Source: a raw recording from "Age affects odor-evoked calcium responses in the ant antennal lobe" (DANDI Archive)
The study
The authors image calcium in the antennal lobe of living clonal raider ants (Ooceraea biroi), about two weeks or two months old, given five general odorants or two alarm pheromones, to ask whether odour coding differs between nurse-like and forager-like ages.

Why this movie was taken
It is one of many odour trials collected to compare the ages; it was not chosen for what it shows. A 20-day-old transgenic worker (young group) received 48% isopropanol, a general odorant, triggered from 2.4 to 7.4 s. GCaMP6s reports calcium in Orco-positive olfactory sensory axons in the glomeruli (two-photon). Right antennal lobe; up is lateral, right anterior, though the picture may be rotated or mirrored. Top row: mean of 4 planes 25-70 µm deep; bottom: mean of 4 planes 85-130 µm deep. Left: fluorescence, with contrast set per row. Right: dF/F against the first 3 volumes (dark grey no change, brighter a rise, darker a fall). 40 volumes, 1.21 s apart, 0-47.18 s; pixels 0.385 µm. Only 8 of 33 planes are used, so some glomeruli are missed. Planes are aligned in x and y only; depth shifts can cause flicker or mottling, and bleaching can cause slow dimming.

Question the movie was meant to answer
Does calcium in the glomeruli change around the isopropanol stimulus, and if so where, when and for how long?

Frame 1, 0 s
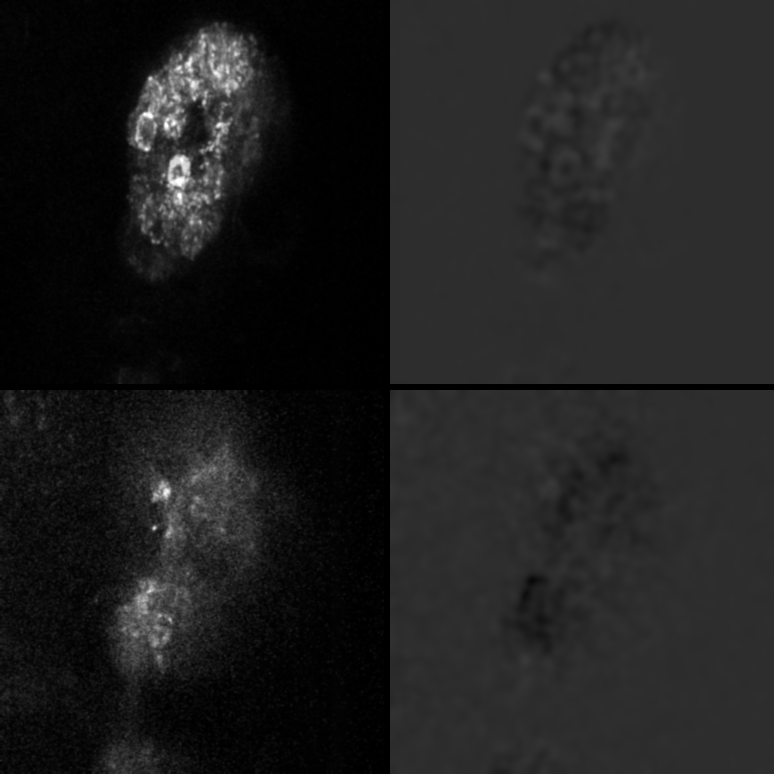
The antennal lobe, the ant's first olfactory centre, is at rest before the odour arrives. Olfactory sensory neurons in the antenna send axons here, and in insects generally those expressing the same receptor converge on one glomerulus. Odour opens receptor-Orco cation channels, the neurons fire, and calcium enters their terminals, driving transmitter release onto projection neurons and local interneurons. GCaMP6s sits in the Orco-positive sensory axons, so this movie reads the lobe's input rather than its output. Isopropanol will test which glomeruli receive that input, and for how long.

The shallow planes show densely packed glomeruli, several as bright rings around dim cores, which fits the known hymenopteran pattern of sensory axons ending mainly in the glomerular rim. The dark gap among them probably holds tissue with few labelled axons, such as a tract or central neuropil. Deeper, labelled axons form a sparser, hazier cluster. Brightness here mixes reporter expression with resting calcium, so the brightest rings need not be the most active.

dF/F is nearly flat in the shallow glomeruli. The deep cluster sits slightly below its baseline mean; since this volume is part of that baseline, a small depth shift or minor spontaneous fluctuation could explain it. No glomerulus stands out as active.

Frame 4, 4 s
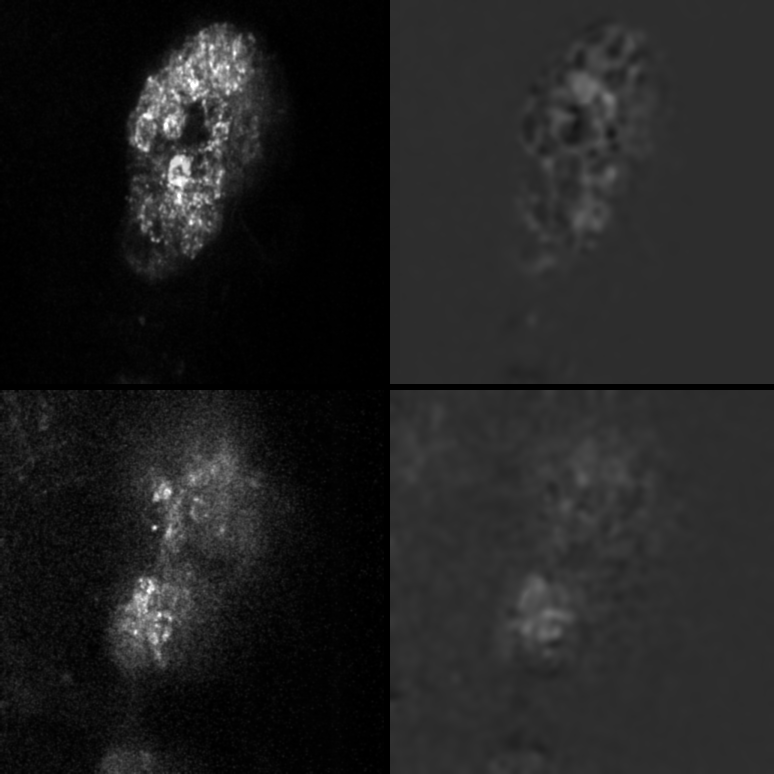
Sensory axons in one shallow region are probably beginning to respond about 1 s after the isopropanol trigger, though the evidence is still slight. GCaMP6s is about 20% above baseline in a compact patch of glomeruli lateral to the dark gap and about 12% above it in a second patch at the medial end, while many neighbours stay flat. Such patchiness fits odour opening receptor-Orco channels in only some receptor classes, with calcium then entering their terminals. In another isopropanol trial of this ant, the gap-side patch was also the first to rise at this moment, while the medial patch was still flat, so the gap-side onset is the firmer of the two.

The deep cluster also brightens, but it had been climbing from its low first volume through the baseline, so its rise cannot all be assigned to the odour. The shallow rims keep their resting arrangement as closely as the baseline volumes match each other, which argues against a large depth shift. Small movements could still contribute to the finer mottling. A true response should strengthen in the same glomeruli while odour continues.

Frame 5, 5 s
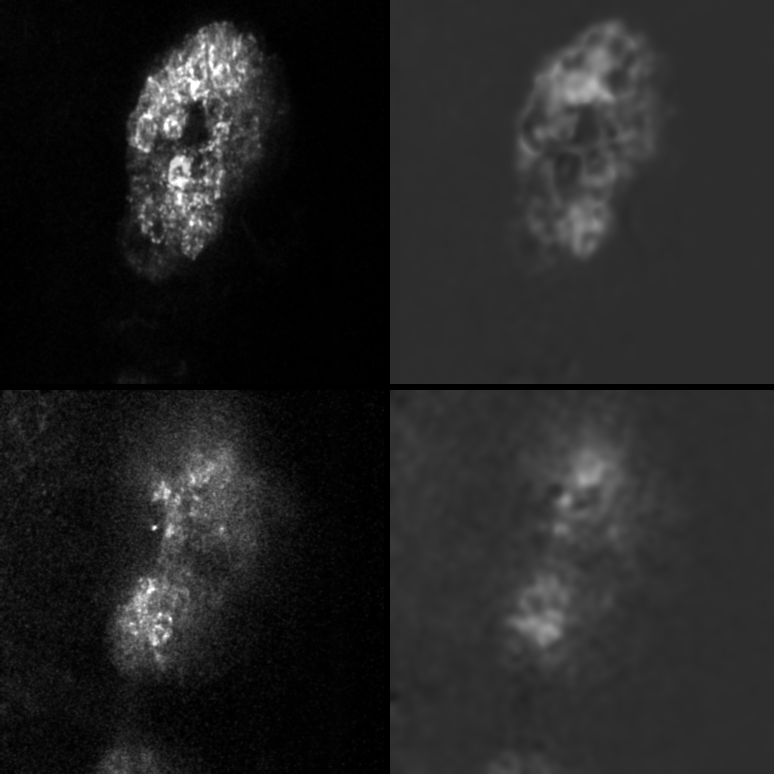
Sensory axons across much of the antennal lobe now respond to isopropanol, with calcium building most strongly in two groups of shallow glomeruli. The patch lateral to the dark gap is about 54% above baseline and the anterior medial patch about 39%, both stronger and wider than at 4 s. Weaker rises cover most of the rest of the shallow lobe, while the rims stay in their resting places. A rise that strengthens in the same glomeruli while anatomy holds favours odour-driven input over a depth shift. The build-up over two volumes probably combines odour arrival, sustained firing and GCaMP6s kinetics.

Deep axons respond too: the medial cluster and the lateral axons are each about 30% above baseline, with the strongest lateral rise beneath the gap-side patch. Out-of-focus light may add to this and to the broad weak component, since even the nearly unlabelled gap brightens slightly. In other isopropanol trials, from this ant and two others, both depths also rose in this volume; this ant's propionic acid trial showed no rise.

The brightest resting ring stays near baseline, so high resting fluorescence does not predict a response here.

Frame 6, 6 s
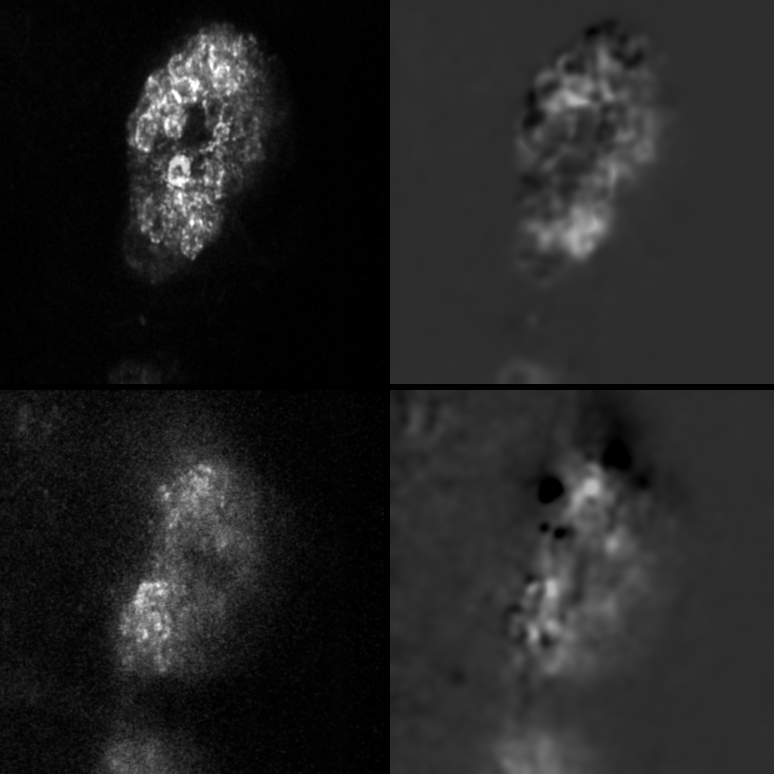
Isopropanol still drives the shallow sensory axons, but the brain has begun to move in depth, so the deep planes can no longer be read the same way. There, small bright axon clusters on the flank and upper edge vanish and leave sharply bounded losses, while the medial cluster changes shape with bright and dark spots interleaved. Presynaptic inhibition could lower terminal calcium, but would not rearrange anatomy like this. Muscle contraction or haemolymph pumping could move the brain; whether the odour provoked it cannot be told.

Most shallow rims still hold their places, which would fit movement starting after those planes had been scanned. The anterior medial patch has strengthened for a third volume, to about 57% above baseline, and posterior medial glomeruli are joining it. The gap-side patch persists at about 33%, weaker and more broken than at 5 s; losses at the lateral edge suggest that slight movement already distorts this side.

Labelled tissue medial to the lobe brightens at both depths. Its deep rise could include an odour response, while its appearance in the shallow planes points to movement. New deep rises within the lobe should not yet be counted as recruited glomeruli.

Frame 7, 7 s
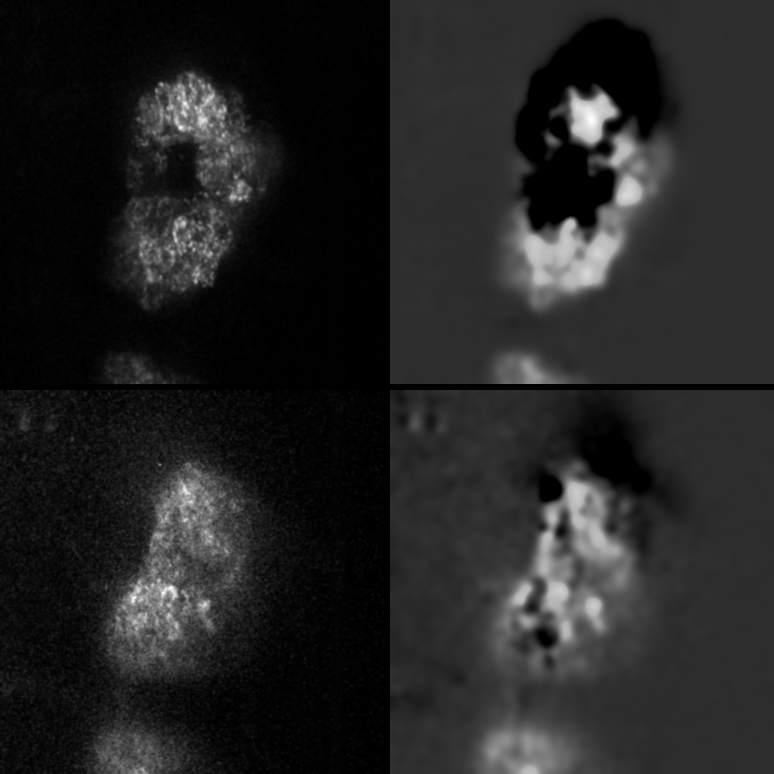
The ant's brain has moved much farther, probably in depth, so at the end of the odour pulse different glomeruli occupy the imaging planes. Shallow glomeruli at the lateral end and the brightest resting ring are gone, and the unlabelled gap has a new outline, too large a rearrangement for calcium to cause. The separate labelled tissue beyond the medial end, clearer in the deep planes at 6 s, now shows strongly in the shallow ones. The shallow planes also look more like the deep resting lobe than like their own, suggesting that deeper tissue has been lifted toward the objective. Muscle contraction in the head or a haemolymph pressure change is a plausible cause; a behavioural reaction to isopropanol is only a guess.

The large rises and losses therefore mostly compare different axons and cannot be read as excitation or inhibition. Odour-driven calcium is probably still present, since the shallow rises at 5-6 s built up while their rims were in place, but it cannot be measured in this volume. Its glomeruli can be judged again only if the resting anatomy returns.

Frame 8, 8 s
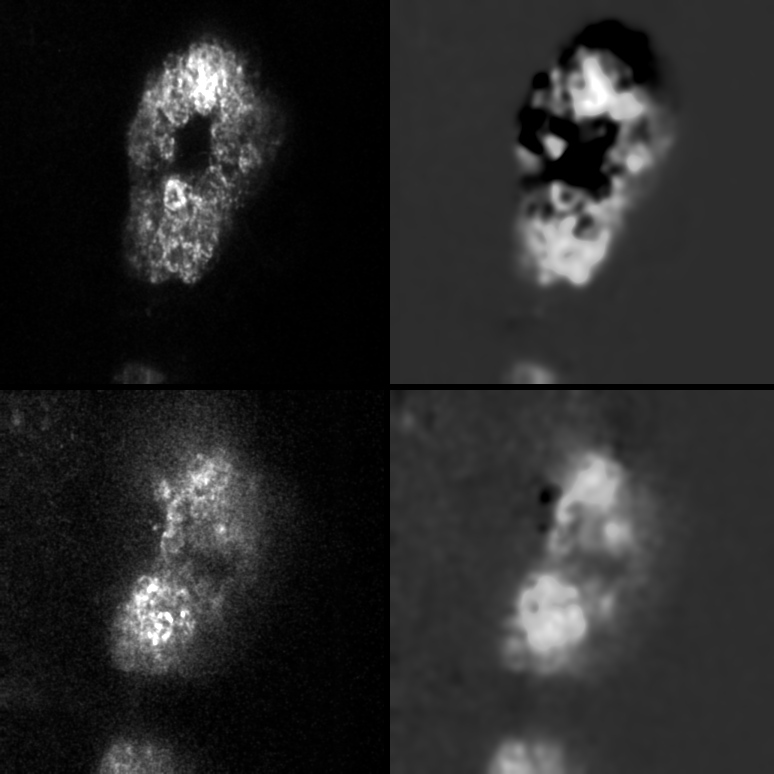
The brain springs back toward its resting position just after the odour trigger ends, and the deep sensory axons reappear loaded with calcium. In the shallow planes, glomeruli refill much of the lateral end, a bright-rimmed glomerulus reappears at the medial edge of the gap, and the labelled tissue beyond the lobe recedes. Reversal within one volume supports displacement, not loss of calcium, as the cause of the large deficits at 7 s. Shallow recovery is still incomplete, with losses around the gap and lateral rim, so rises there cannot yet be measured.

The deep planes have largely regained their axon pattern, which would fit the brain returning while the volume was being scanned. Their medial cluster is now about 90% above baseline almost throughout, where gains and losses were interleaved at 7 s. Lingering odour, continued firing and GCaMP6s decay would all let such a rise outlast the pulse. In another isopropanol trial of this ant, with no displacement, the same cluster had roughly doubled by this time, so isopropanol-evoked calcium is the best explanation. The tissue beyond the medial end brightened comparably there too; here its deep signal may also be odour-evoked.

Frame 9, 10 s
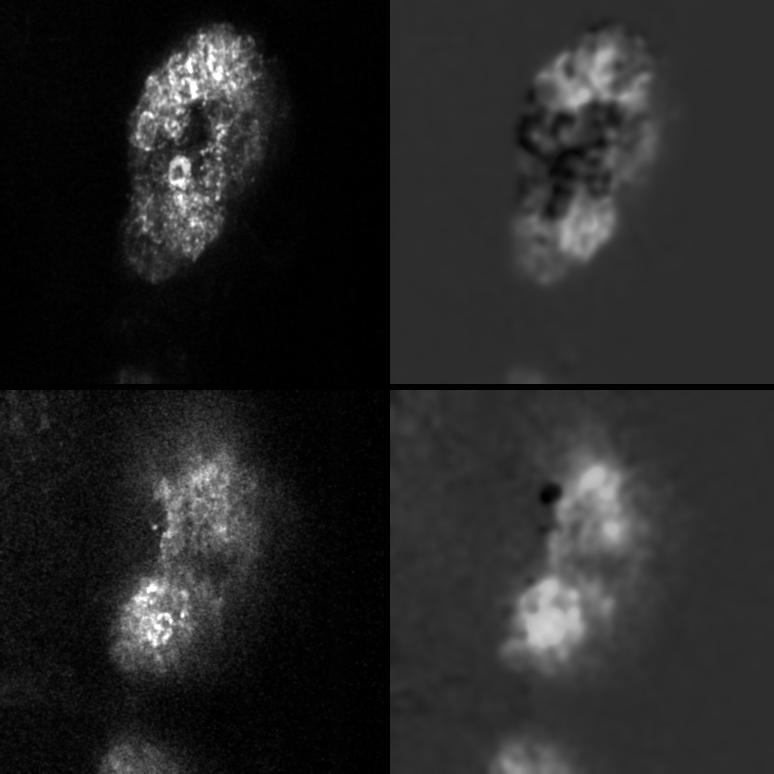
The brain is nearly back at its resting depth about 2 s after the trigger ends, and sensory axons remain loaded with calcium at both depths. Shallow rims fill the lateral end and the bright-ringed glomerulus stands out beside a smaller gap. Such fast refilling confirms that displacement caused much of the 8 s pattern.

With the anatomy restored, the gap-side patch is about 50% above baseline and the anterior medial one nearly 60%, close to their levels during the odour. Posterior medial glomeruli, hardly raised at 5 s, are now similarly high. These glomeruli match those active in another isopropanol trial of this ant, so they most likely carry odour-evoked calcium outlasting the pulse. A slight remaining displacement could still alter the medial values.

The deep medial cluster keeps nearly the same axon pattern as at 8 s and remains about 70% above baseline, again matching that other trial. The tissue beyond the lobe stays bright in the deep planes but fades from the shallow ones, as a calcium rise there would predict better than displacement. A small posterior-flank loss suggests minor misalignment, not a change large enough to explain the whole deep rise.

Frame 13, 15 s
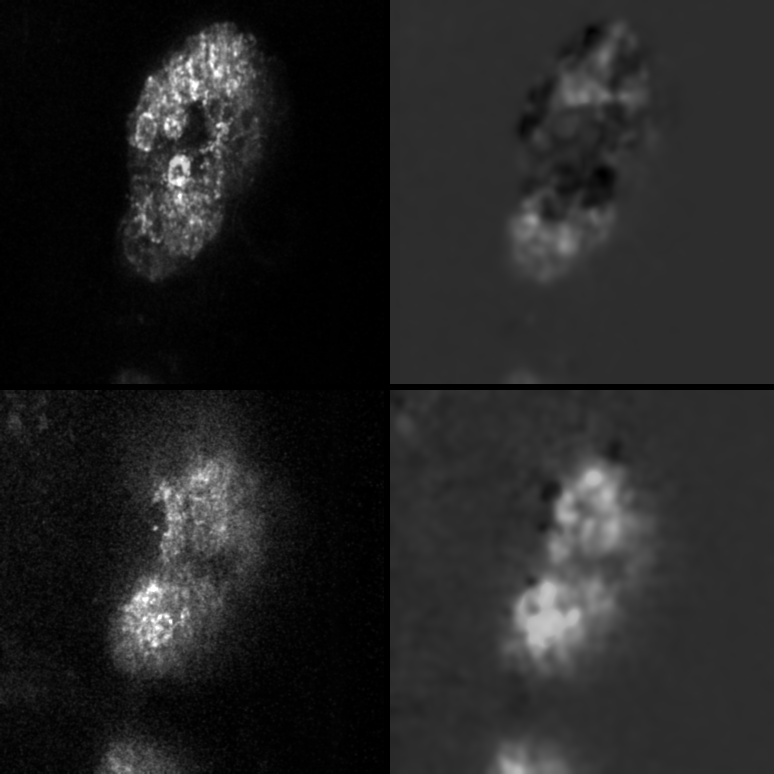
The shallow sensory axons are clearing calcium while the deep ones hold theirs, about 7 s after the trigger ended and with the shallow lobe back at its resting depth. The rims now match the baseline as closely as baseline volumes match each other. The gap-side rise falls steadily from about 44% to 26% and the anterior medial rise from about 39% to 18%. A gradual decline with anatomy in place fits ending odour input, calcium extrusion and slow GCaMP6s decay.

Not everything falls together. Posterior medial glomeruli stay about 50% above baseline and the deep medial cluster stays near 65-70%. Different receptor classes may keep firing for different times, perhaps because some remain sensitive to residual odour. In carpenter ants, projection-neuron calcium also ranges from brief to prolonged, often returning slowly after the odour ends (PMC2841603).

The tissue beyond the medial end also stays bright in the deep planes. Its long rise accompanies the lobe's own response and does not by itself show a depth offset. A mild deficit around the ringed glomerulus could be bleaching, which dims this ant's lobe in other trials, or reduced resting activity.

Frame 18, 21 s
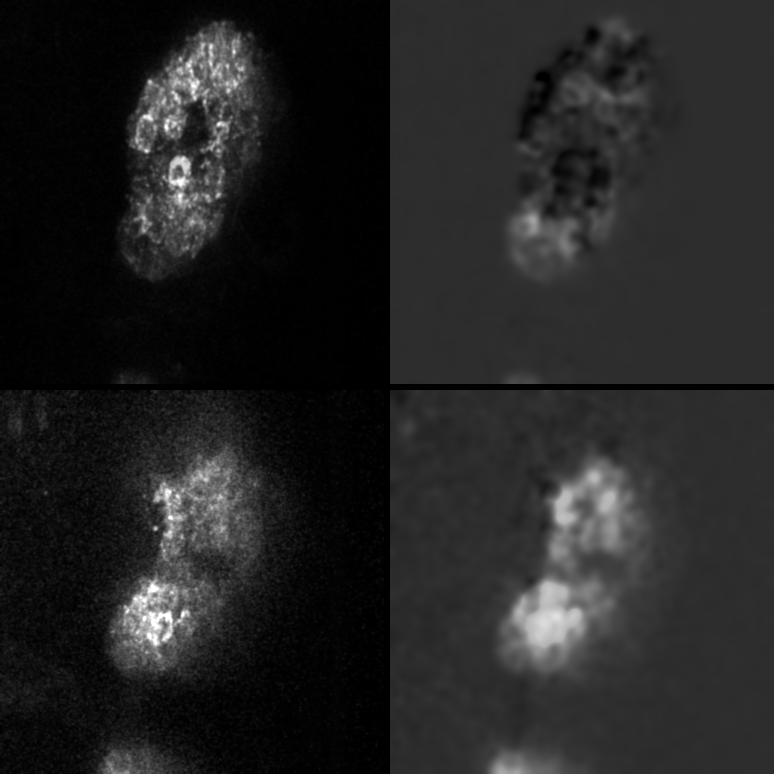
The deep sensory axons now strengthen again, long after the odour trigger ended, while the shallow response keeps fading. From 15 to 19 s the medial cluster climbs from about 64% to 90% above baseline, then eases by 21 s. The axon pattern changes little at either depth, so a large depth shift is unlikely. Residual isopropanol or renewed firing could sustain this calcium; GCaMP6s alone normally decays within a few seconds. In another isopropanol trial this cluster also stayed strongly raised at this time, but was already declining smoothly, so the second rise may be particular to this trial and small movement could add to it.

In the shallow lobe, the lateral band beside the gap continues to fade, to about 12% above baseline, as calcium clearance predicts. The anterior medial glomeruli fluctuate between 10% and 27% above baseline without sinking below it, while their posterior neighbours stay about 50% raised. The mild deficit near the ringed glomerulus comes and goes, and another deepens slightly along the posterior-lateral edge. Suppression of ongoing firing, bleaching or slight drift could each contribute to those losses.

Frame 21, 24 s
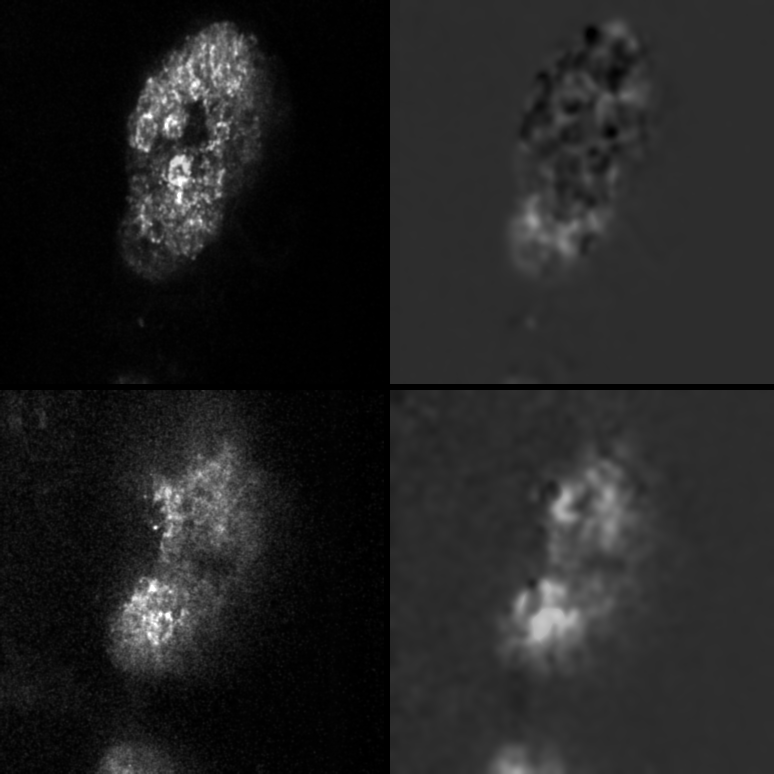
The deep sensory axons are now clearing calcium, about 14-17 s after the odour trigger ended. The medial cluster falls from about 74% to 49% above baseline, contracting to a core, and the lateral axons fade with it. This is better explained by ending receptor input and calcium extrusion than by the brain easing back to rest, because the axon pattern comes no closer to its baseline arrangement while the signal drops. Another isopropanol trial of this ant showed a similar decline without any displacement. The tissue beyond the medial end dims in parallel, as expected if its labelled axons responded too.

The shallow response has nearly ended. The lateral band is within about 10% of baseline and breaks into mottling, leaving anterior medial glomeruli slightly raised and their posterior neighbours still about 45% up. Their slower decay keeps the end of the response different between glomeruli. The deficit around the ringed glomerulus largely lightens, which fits relief from suppression or a small shift in position better than bleaching alone. Bleaching may still contribute to the slightly low lateral end.

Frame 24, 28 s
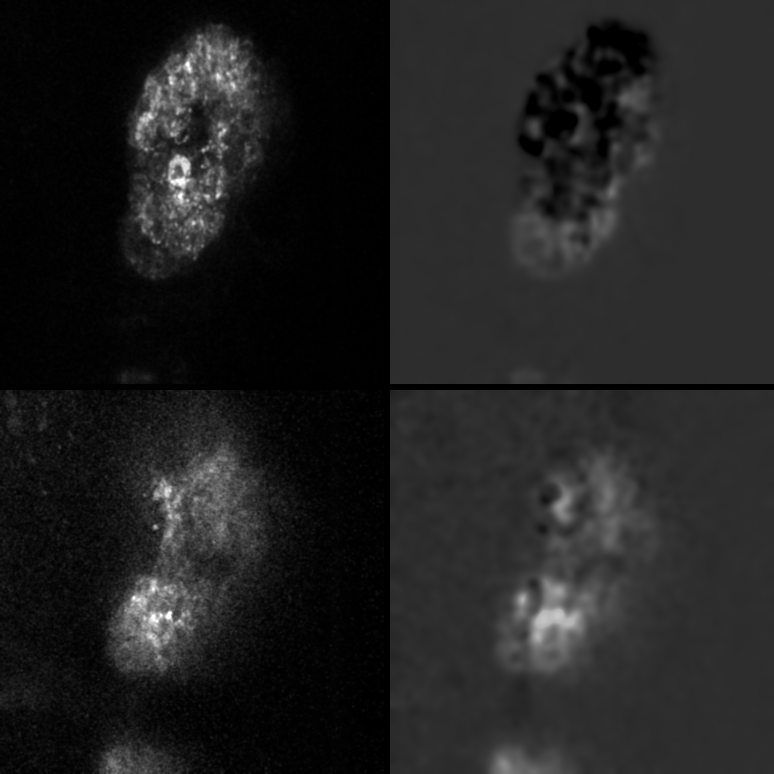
The ant's brain shifts abruptly in depth again, more than 20 s after the odour trigger ended, interrupting the slow calcium decline. The lobe is nearly steady through 27 s. Then, within one volume, the bright glomerulus just posterior to the gap breaks up, the gap loses its sharp outline, and losses spread across the lateral half of the shallow lobe. Falling calcium should dim these sensory axons without erasing their rims, so inhibition or simple clearance is unlikely to be the main cause. The brightest ring stays whole, so this shift is much smaller than the one at 7 s.

The deep planes change less: the medial cluster's raised core becomes a band with a fainter rim medial to it, and losses sharpen on the posterior flank. Tissue beyond the lobe gains slightly in the shallow planes, and the pattern of shallow change partly resembles the larger 7 s shift, so the brain has probably moved the same way.

A second shift without the odour trigger suggests spontaneous muscle contraction or haemolymph pumping, and weakens my guess that the first was a reaction to isopropanol.

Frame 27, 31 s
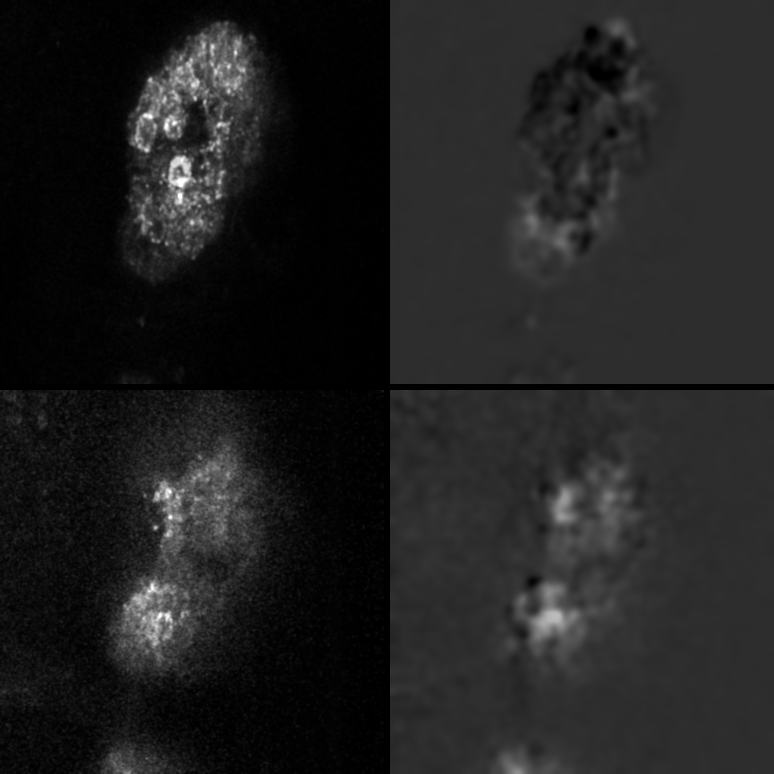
The ant's brain springs most of the way back within one volume, so the 28 s event was a brief displacement rather than a lasting fall in sensory-axon calcium. By 29 s the bright-rimmed glomerulus just posterior to the gap is whole again, as is its neighbour on the lobe's edge, and the dark shallow losses have largely eased. The same fast-out, fast-back course as at 7-10 s fits a transient muscle contraction or pressure pulse, though neither is visible here.

With the anatomy restored, the deep axons go on clearing calcium. The medial cluster falls from about 47% to 24% above baseline between 29 and 31 s, the lateral axons fade, and tissue beyond the lobe dims in step. The shallow rims hold steady through this fall, so it is probably the tail of the isopropanol response rather than continued settling. A core of the deep cluster remains raised.

Posterior medial shallow glomeruli also decline but stay above baseline. A mild deficit persists across much of the rest of the shallow lobe even with clear anatomy; bleaching of the size seen in this ant's other trials could explain it, with small displacement adding to the darker lateral end.

